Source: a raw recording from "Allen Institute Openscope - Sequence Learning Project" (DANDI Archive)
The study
Head-fixed mice on a running wheel passively watch three 2 s greyscale natural movie clips (A, B, C) while two-photon imaging records four visual cortical areas at two depths each. The project asks whether cortical neurons come to predict a learned sequence, and whether this is common to several areas.

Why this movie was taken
It is one excerpt of many, not chosen for its content. Mouse 677038 (female, 102 days, Cux2-CreERT2;Camk2a-tTA;Ai93) is awake, 69 min into a training session, in the random-order block after 500 A-B-C repeats. Field: primary visual cortex (V1), 169 µm deep. GCaMP6f in upper-layer excitatory neurons brightens when a cell fires. Left: fluorescence. Right: same field as dF/F against each pixel's median in this clip, 0% black to +36% white. Flickering speckle is noise. 142 frames, about 0.42 s apart, 0-59.26 s; each averages 4 raw frames, so fast events are blurred. Pixels 1.21 µm; smoothed, motion-corrected by the authors. Stimulus onsets every 2 s from grey -1.2 s, A 0.8 s: grey A C C A C grey B C C B C C grey B B A C B A B C B A A A B A B A A. Mean running speed: 0 cm/s until 12 s, then 1, 7, 30, 4, 2 per 3 s bin to 27 s, then 0.

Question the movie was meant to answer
Which cells change brightness, when, and is there any relation to clip, grey screen or running?

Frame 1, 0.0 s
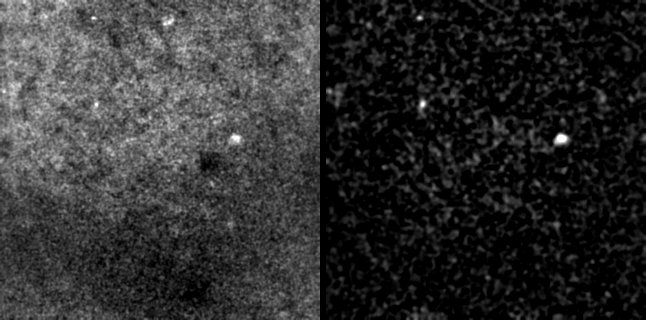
The tissue is upper layer 2/3 of V1 in an awake mouse, where excitatory pyramidal neurons combine thalamus-driven input, relayed largely through layer 4, with local recurrent and feedback input. Spikes open voltage-gated calcium channels, and the calcium brightens GCaMP6f within tens to hundreds of milliseconds, then fades over roughly a second. In other V1 recordings this layer fires sparsely, its cells prefer particular image features, and running changes their gain. Here random clip order, after 500 A-B-C repeats, helps separate responses to a clip from responses to its learned position, with grey screens and one running bout as further comparisons.

Now the mouse is still, 1.2 s into grey, and the network is mostly quiet. One soma-sized spot right of centre is far above its median, so this neuron has probably fired within the last second or so, either spontaneously, to grey onset, or as a lingering response to whatever came before. Two smaller spots toward the upper left are also raised and could be edges of somata or processes. A bright cluster near the top barely shows in dF/F, so it is near its usual level rather than newly active. The diffuse haze is probably neuropil, and the dark round gap beside the active cell is probably a blood vessel.

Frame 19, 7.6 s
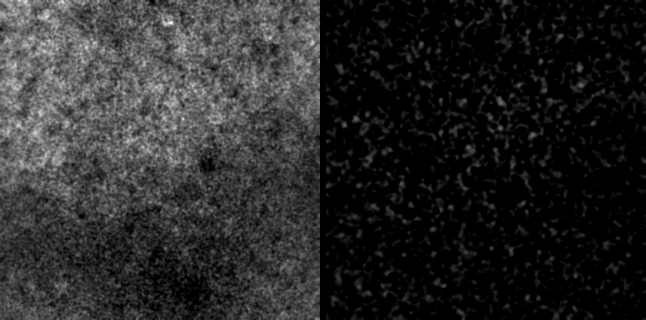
Single pyramidal cells fire in brief, scattered bouts that hand over from one to another, while most of the layer stays near baseline. The neuron active during grey is back in the background as A begins, so its firing had ended and its calcium was being cleared. A few other cells then rise, the clearest at the left edge 0.5 s into A. At 2.1 s, 1.3 s into A, the soma just below the persistently bright cluster fires very strongly. By 2.5 s it is already dimming, while an upper-left soma that began to rise beside it in time reaches its peak. Both have largely faded by 3.4 s, when a right-edge neuron is raised 0.6 s into C, followed at 3.8 s by a different upper-right cell.

Little stands out during the second C, in which the right-edge neuron stays quiet, or in the repeat of A, now 0.8 s in. The late-A and C cells could each prefer an image feature at that moment of the clip, but the one repeat of C failed and the repeat of A has not reached the matching phase, so unreliable or spontaneous firing fits equally well. The mouse is still, so running cannot explain these transients.

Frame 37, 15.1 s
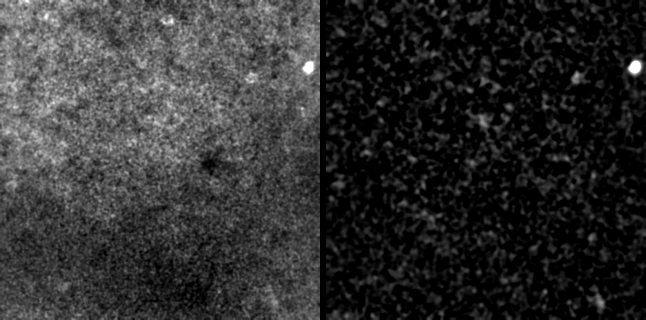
V1's upper layer now repeats two responses at matching clip phases, before any walking. The soma just below the bright cluster fires very strongly 1.2 to 1.6 s into the second A, the phase at which it fired in the first, and by 8.8 s, as A gives way to C, only a fading residue is left. Image content in the second half of A probably drives it. The right-edge neuron is likewise raised 0.4 s into the next C, close to its earlier phase. The upper-left soma does not reappear, so its response was not reliable for A. The network is then near its quietest late in C and early in grey.

Late in grey, at 12.6 s, three separate somata are raised with no clip on screen. By 13.9 s they have faded, but from 0.6 to 1.5 s into B the background is raised across the field, and it falls again by 1.9 s. This is most likely neuropil calcium driven by B, although arousal from the first slow walking could add to it. At 15.1 s, 0.3 s into C, the right-edge neuron fires strongly, with weaker neighbours. It responded near this phase with the mouse still, so running is not required, though it may have raised the gain.

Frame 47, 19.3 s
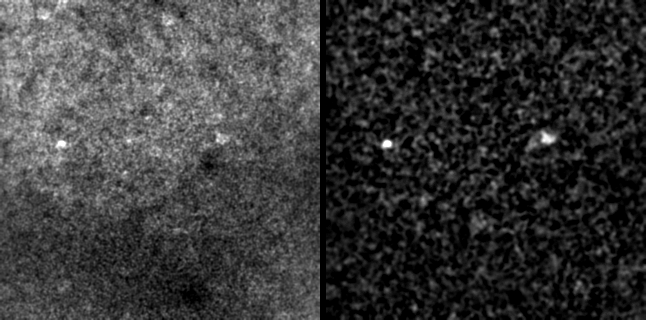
The right-edge neuron keeps responding early in C: strong 0.3 s into one C, almost gone by 1.6 s, then strong again 0.4 to 0.9 s into the next. Since its calcium was cleared in between, these are two firing bouts. It has now fired early in four of five C clips, at rest as well as while walking, so a feature early in C or the clip change probably drives it, with an occasional failure.

At 17.7 s, 0.9 s into the second C, a lower-left soma fires strongly with several weaker cells. Another pyramidal cell left of the vessel takes over by 18.1 s. Within 0.4 s it fades to a ring, as expected when the indicator is mostly outside the nucleus, while an upper-right cell stays raised. Half a second into B, activity has moved to a left-hand soma and to a cell beside the vessel that was faintly raised late in the first C.

Running is building to its 30 cm/s bin, and about six cells are detectable together at 17.7 to 18.1 s, no more than early in the first A, so single-cell firing remains sparse. Background peaks mid-clip and is low at 18.5 s, so neuropil does not simply follow speed.

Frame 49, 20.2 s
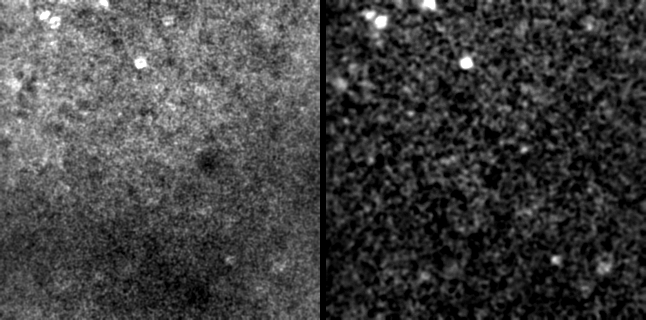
During the fastest bin of running, more pyramidal cells fire together while the active group still turns over within half a second. About ten cells are detectable at once at 19.8 and 20.2 s, against two or three in a typical earlier view. By 19.8 s, 1 s into B, the left-hand soma has dimmed and the cell beside the vessel is back to background. An upper-left soma and a left-edge soma now fire strongly, with two cells at lower right. At 20.2 s most of these have dimmed, though one lower-right cell persists, while a close neighbour of the upper-left soma, a cell at the top edge and a solitary cell below it are strongly active.

Running probably raises gain, while changing image features select which cells fire; a pure speed signal should not swap cells so quickly. None of these cells stood out 1.1 s into the previous B, when the mouse barely moved, fitting added gain or unreliable firing. Running can also shift focus, although such isolated, strong rises favour firing.

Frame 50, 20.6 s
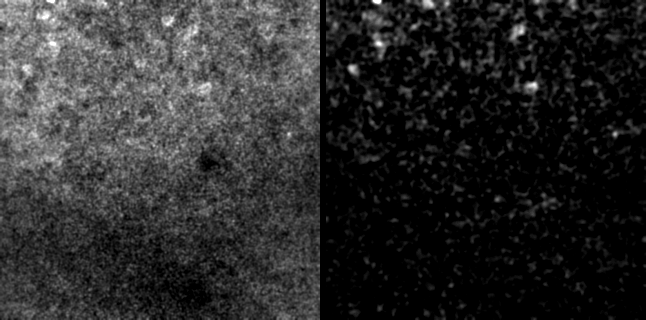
The layer hands over again to a different set of pyramidal cells as B ends, 1.8 s in and still within the fastest running bin. The solitary neuron falls from one of the strongest signals to a faint residue, the top-edge cell dims, and the two lower-right cells return to background. A cell above the vessel now rises, with others nearer the top, at the upper left and toward the left edge, all fairly modest apart from one cut off by the top edge.

Diffuse neuropil signal drops across most of the field, least near the top, even though the mouse is running, so speed alone does not set it. The previous B, with the mouse barely moving, ended with the same fall, so late-B drive is probably weaker. A focus shift is a poor explanation for so large a drop in 0.4 s, because the persistently bright cluster does not dim. The rapid turnover of cells therefore still reads best as feature-driven firing.

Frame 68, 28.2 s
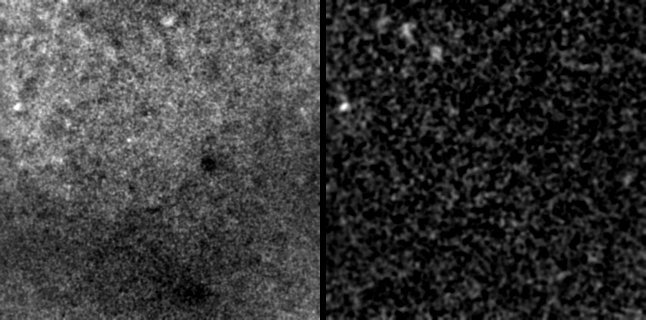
As running subsides, the layer returns to sparse firing, nearly silent 1.1 s into C at 21.9 s. Slowing probably lowers gain, but this phase of C may also drive few cells. The right-edge early-C neuron also fails in this clip.

At 23.1 s, 0.3 s into the next C, two right-edge neurons and a left-hand soma are active, with a weaker cell below the vessel. The upper right-edge neuron is the earlier early-C responder, so it has now fired in five of seven C clips, here without fast running. It dims and rises again 1.6 s into C, when two different left-hand somata are active.

In grey, at 25.2 s, a right-edge neuron fires so strongly that its branching proximal dendrites light up with the soma, probably because back-propagating spikes open calcium channels there. A top-right neuron peaks at 25.6 s, dims to about half, then brightens again at 26.9 s, just as B begins, so it fired again, through internal input or grey-evoked drive. By 28.2 s, 1.4 s into B, it is quiet, while a left-edge cell and two weaker upper-left ones are raised. Background has been raised since mid-B with the mouse still, so running is not required.

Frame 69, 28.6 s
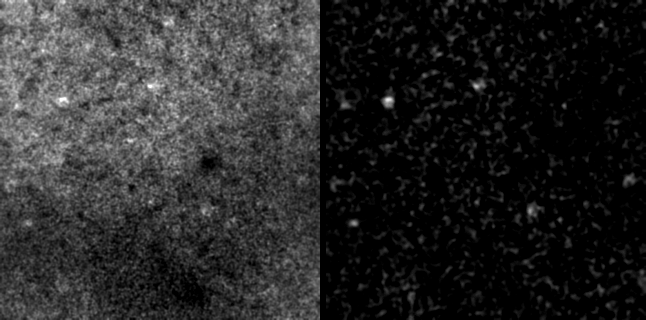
The layer changes its active cells again 1.8 s into B, now with the mouse still, so this handover does not need running. The left-edge neuron has fallen from strong to a faint rim-like residue and the two weaker upper-left cells are back in the background, so their firing has stopped or slowed sharply. In their place a left-hand soma fires strongly, with weaker cells above and left of the vessel, just below it and at lower left. A right-edge cell already faint at 28.2 s stays modestly raised. Changing image content late in B probably recruits this set, though spontaneous firing fits too.

Diffuse signal, probably neuropil, drops across the field from 1.4 to 1.8 s into B, as it did at the end of both earlier B clips, once while barely walking and once in fast running. Three falls at the same phase favour a stimulus-locked decline in local and incoming axonal activity.

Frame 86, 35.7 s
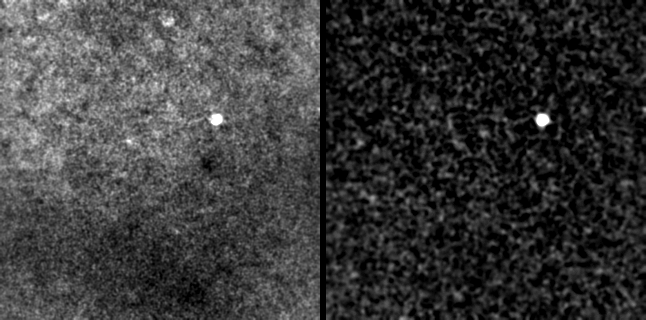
The layer keeps firing sparsely with the mouse still, and a few neurons now fire hard, probably in bursts. At 29.8 s, 1 s into B, one upper-left soma is strongly active. By 30.3 s, 1.5 s in, it has given way to the left-edge neuron that fired at this phase of the previous B, joined by another upper-left soma with a short process and a right-edge cell. That repeat favours tuning to late-B content.

At 31.1 s, 0.3 s into A, a left-hand neuron lights up with its proximal dendrites, probably because back-propagating spikes open calcium channels there. It is much dimmer 0.8 s later, when a cell just above the vessel is modestly raised. The soma below the bright cluster stays silent throughout this A, its first miss.

In C the right-edge neuron fires again at 33.2 s, its sixth response in eight C clips, and a left-hand soma fires strongly until 34 s, much as it did in the C near 24 s. Neuropil signal falls by 1.7 s into C and is raised again in B, so the late-clip drop is not unique to B. The cell above the vessel now dominates the field, although it was quiet 1 s into the previous B, so image content alone does not predict its firing.

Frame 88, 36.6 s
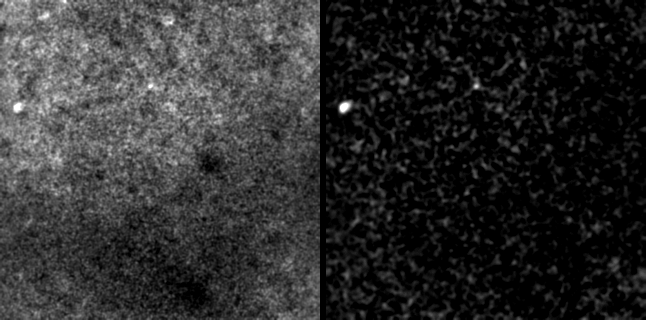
The layer again hands firing to another cell late in B, with the mouse still. The neuron above the vessel drops from the strongest signal to near background within 0.4 s, so its firing stopped abruptly. So fast a fall suits a few spikes better than the sustained burst I suggested, as GCaMP6f usually clears more slowly after long bursts.

By 36.1 s, 1.3 s into B, the left-edge neuron fires strongly, with a faint trail above it that may be a dendrite. It has now fired in three B clips in a row, each time between about 1.3 and 1.5 s, which supports tuning to late-B content. An upper-left soma also rises weakly, but it lies closer to the left edge than the neuron's earlier companions, so the pairing is not fixed. The upper-left soma then fades, but the left-edge neuron stays strong at 1.8 s, whereas in the first of those clips it had nearly faded by then. Firing therefore probably continued, with trial-to-trial variability in duration.

The neuropil signal falls at 1.8 s, as in all four earlier B clips, which strengthens stimulus locking.

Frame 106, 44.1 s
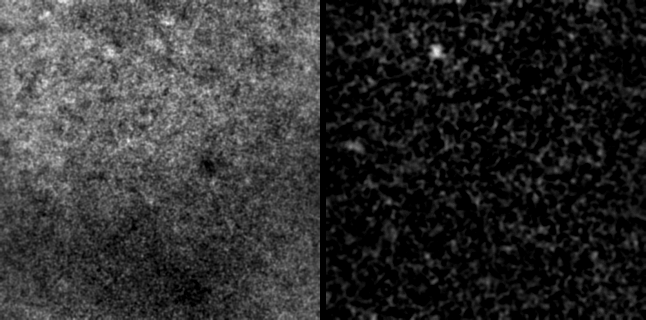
V1's upper layer repeats two selective responses, then fails to repeat one, with the mouse still throughout. The soma below the bright cluster fires strongly again 1.4 s into A, at 38.2 s, after silence in the previous A, and is fading by 1.9 s; a cell in the upper-left corner fires with it. The left-edge neuron, whose last residue had cleared early in A, then fires 1.1 to 1.5 s into B, with a short process above it that is probably a dendrite. This is its fourth B in a row, favouring tuning to late-B content. Yet at 44.1 s, 1.3 s into the next B, that soma is silent; instead an upper-left soma, at the place of its companion near 28 and 30 s, fires with a weak left-hand cell. The drive is therefore probably probabilistic or variable in timing.

A cell above the vessel fires late in B, returns to baseline, and fires again 0.8 to 1.2 s into C, so these are separate bouts. The right-edge early-C neuron is only weakly raised in this C. Neuropil is low 0.1 to 0.3 s into B but raised mid-clip, so its rise follows B onset with a delay.

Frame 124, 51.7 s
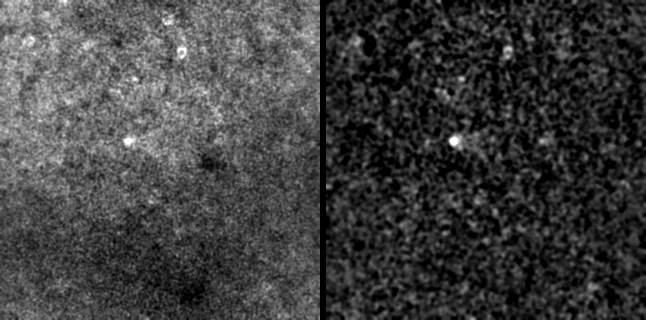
V1's upper layer now repeats activity across three consecutive A clips, with the mouse still. A left-hand soma and a cell above the vessel fire together 0.6 s into the first A; the vessel cell fires again 0.7 s into the second without its partner; and both return 0.4 s into the third, the vessel cell only weakly. They match the cells active in A around 31 s in position, favouring tuning to the first half of A.

The soma below the bright cluster fires in all three: 1.4 s into the first A, from 1.1 s in the second and from 1.2 s in the third, fading in between. It has now fired in this phase of six of the seven A clips, whether A followed grey, C, B or A, so current image content explains it best. In the first of these clips its calcium has cleared 0.4 s later, whereas after the third a dim ring remains 1.3 s after the last peak, so the amount of firing varies between trials. An upper-left soma joins it late in the second A.

At 0.9 s into B, a compact spot left of the vessel is strongly active, perhaps a dendrite or small soma slice. Neuropil fell late in A and rises again mid-B, matching earlier cycles.

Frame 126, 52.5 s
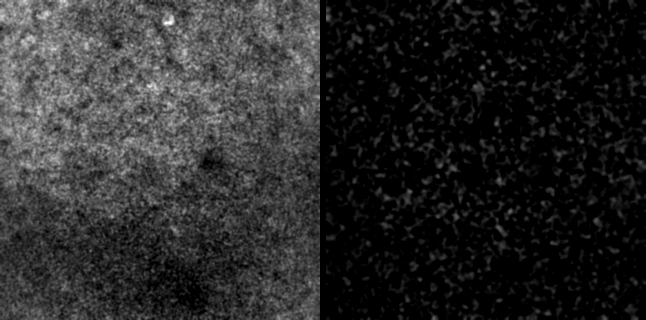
V1's upper layer passes through one strong mid-B firing event and then goes almost silent as B ends, with the mouse still. An upper-left soma, only faintly raised 0.9 s into B, fires very strongly at 1.3 s. It lies about 100 µm from the upper-left soma active at this phase of the previous B, so it is a different cell and gives no repeat. The compact spot left of the vessel has largely faded by then, while a weaker cell below and left of it and a small spot at upper right are briefly raised. By 1.7 s nothing stands out, and the left-edge late-B neuron again fails to appear.

Neuropil drops sharply at this phase of B, as it has in every B so far, eight in all, again favouring a stimulus-locked fall. The strong soma leaves little residue after 0.4 s, so its firing was probably brief. A focus shift is unlikely to be hiding signal, since the persistently bright cluster does not dim.

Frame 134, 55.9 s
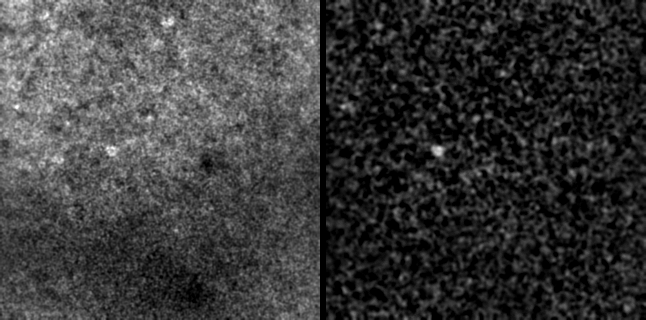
V1's upper layer fires its strongest A response again, with the mouse still. Early in A only a few weak cells are raised, including two left-hand somata. By 53.8 s, 1 s into A, a neuron above and left of the vessel fires strongly. It fades as the soma below the bright cluster takes over from 1.4 s, and this cell stays very bright at 1.8 s. It has now fired in the second half of seven of eight A clips, the last five in a row, supporting tuning to mid-to-late A content. Its responses have come after grey, C, B and A, so no particular preceding clip is needed; variable gain could explain the single miss.

By 55.5 s, 0.7 s into B, that cell is at baseline. Diffuse signal, probably neuropil, is low late in A and rises again mid-B, extending the stimulus-locked cycle. At 1.1 s into B, a soma left of the vessel is moderately active; it was weakly raised near this phase of the previous B too. The upper-left cell that fired so strongly in that clip is silent.

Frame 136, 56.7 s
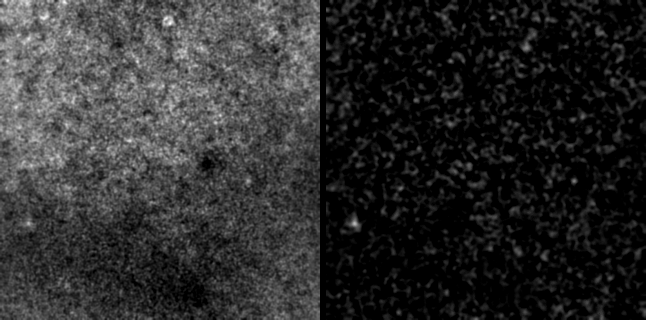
V1's upper layer passes from mid-B to late-B firing and then falls nearly quiet, with the mouse still. The soma left of the vessel remains strong at 1.5 s into B, so it probably kept firing. The left-edge neuron, only faintly raised at 1.1 s, joins it strongly. It has now fired late in five of nine B clips, here after two misses, supporting real but unreliable tuning. At 1.9 s both are gone and a lower-left soma is moderately active. A soma in the same place was raised at the end of B near 28.6, 30.7 and 40.8 s and just after B at 45.0 s, so it is probably tuned to the last moments of B.

Neuropil declines over the same steps, completing a late fall in all nine B clips, consistent with waning stimulus-locked input. The persistently bright cluster keeps its contrast, so the loss of both strong somata within 0.4 s more likely reflects brief firing than a change of focus.

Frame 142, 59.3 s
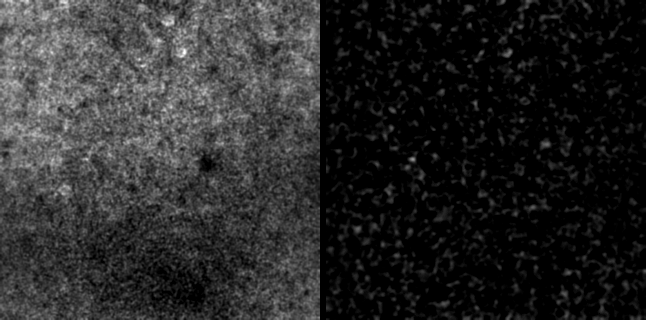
V1's upper layer gives its most repeatable A response once more, with the mouse still. At 57.2 s, 0.4 s into A, a left-hand soma fires alongside a small upper-right spot. The left-hand soma is not the early-A cell seen around 45 and 49 s, but the upper-right spot was also raised early in A at 1.3 and 7.1 s. Both are gone by 0.8 s. The soma below the bright cluster then fires very strongly at 1.2 s, beside a weaker upper-left cell at the position of one that fired in C near 24 s, and stays bright at 1.6 s. It is much dimmer as the next A begins, and only a faint cytoplasmic ring remains by 59.3 s, when little else is active.

This cell has now fired in the later part of eight of nine complete A clips, including the last six: two after A and four after B. Current image content therefore explains it better than predicted order, with one unexplained miss.

Neuropil is again lowest late in A, while this soma stays bright. Its dip at 0.8 s and rebound near 1.2 s also follow the pattern of most earlier A clips, so both favour stimulus locking.

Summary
Layer 2/3 pyramidal neurons in V1 receive thalamus-driven, recurrent and feedback input, and GCaMP6f reports the calcium that enters when they spike. Firing stayed sparse: usually one to three cells were clearly active at a time, and the set often changed within about half a second. About ten were active together at 19.8-20.2 s, in the fastest running. Similar handovers with the mouse still show that running is not required. Several cells recurred at matching clip phases: a soma below the bright cluster in the second half of A (8 of 9 complete A clips, from 2.1 to 58 s), a right-edge cell early in C (6 of 9, plus one weak response), and a left-edge cell late in B (5 of 9). Diffuse signal, probably neuropil, rose in the middle of every B and fell at its end. By 59.3 s the layer was nearly quiet.

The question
The movie answers this partly. Clip content has the best support. The soma below the cluster fired only in A, apart from residue just after it, and after every kind of preceding stimulus: grey, C, B and A. It missed only the A at 30.8 s. The B and C cells were as clip-specific but missed more trials, as expected if V1 neurons fire in short, well-timed but stochastic episodes during natural movies (PMC8397750). Cells also fired in grey (0, 12.6, about 25-27 s), including one with its dendrites at 25.2 s, which could be spontaneous or evoked by the change to grey. Running coincided with more active cells, but one bout overlapping B and C cannot separate gain from content, and the tuned cells responded with the mouse still. Learned prediction was not tested: there is no ordered block here.

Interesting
First, the diffuse signal fell late in all nine B clips, and was low late in A and C, with or without running. A very similar time course appears in another area of this mouse and in another mouse's V1, and the persistently bright cluster did not dim at the falls checked, so focus is not a good explanation. Local and incoming axons may share a stimulus-locked rhythm; neuropil responses in V1 are known to be more reliable than those of neighbouring somata (PMC5519560). I am sure of the locking, less sure of the source, because about three quarters of the change also appears inside the dark vessel, so out-of-plane fluorescence or stray screen light may contribute. A recording with the screen on and the laser off, or imaging axons alone, would test this.

Second, the later-A soma skipped one A although another A-responsive cell fired strongly in it. Its inputs may be stable while its gain varies with internal state. I am sure of the responses, unsure of the cause. Tracking it across the session with pupil size and whisking would help.

Third, the cluster near the top stayed bright with little dF/F change, sometimes ring-like. It could be tonically active cells, high indicator expression, or stressed cells with raised calcium. I am sure it persists, unsure why. Calcium-insensitive excitation, a z-stack and targeted electrical recording could separate these.

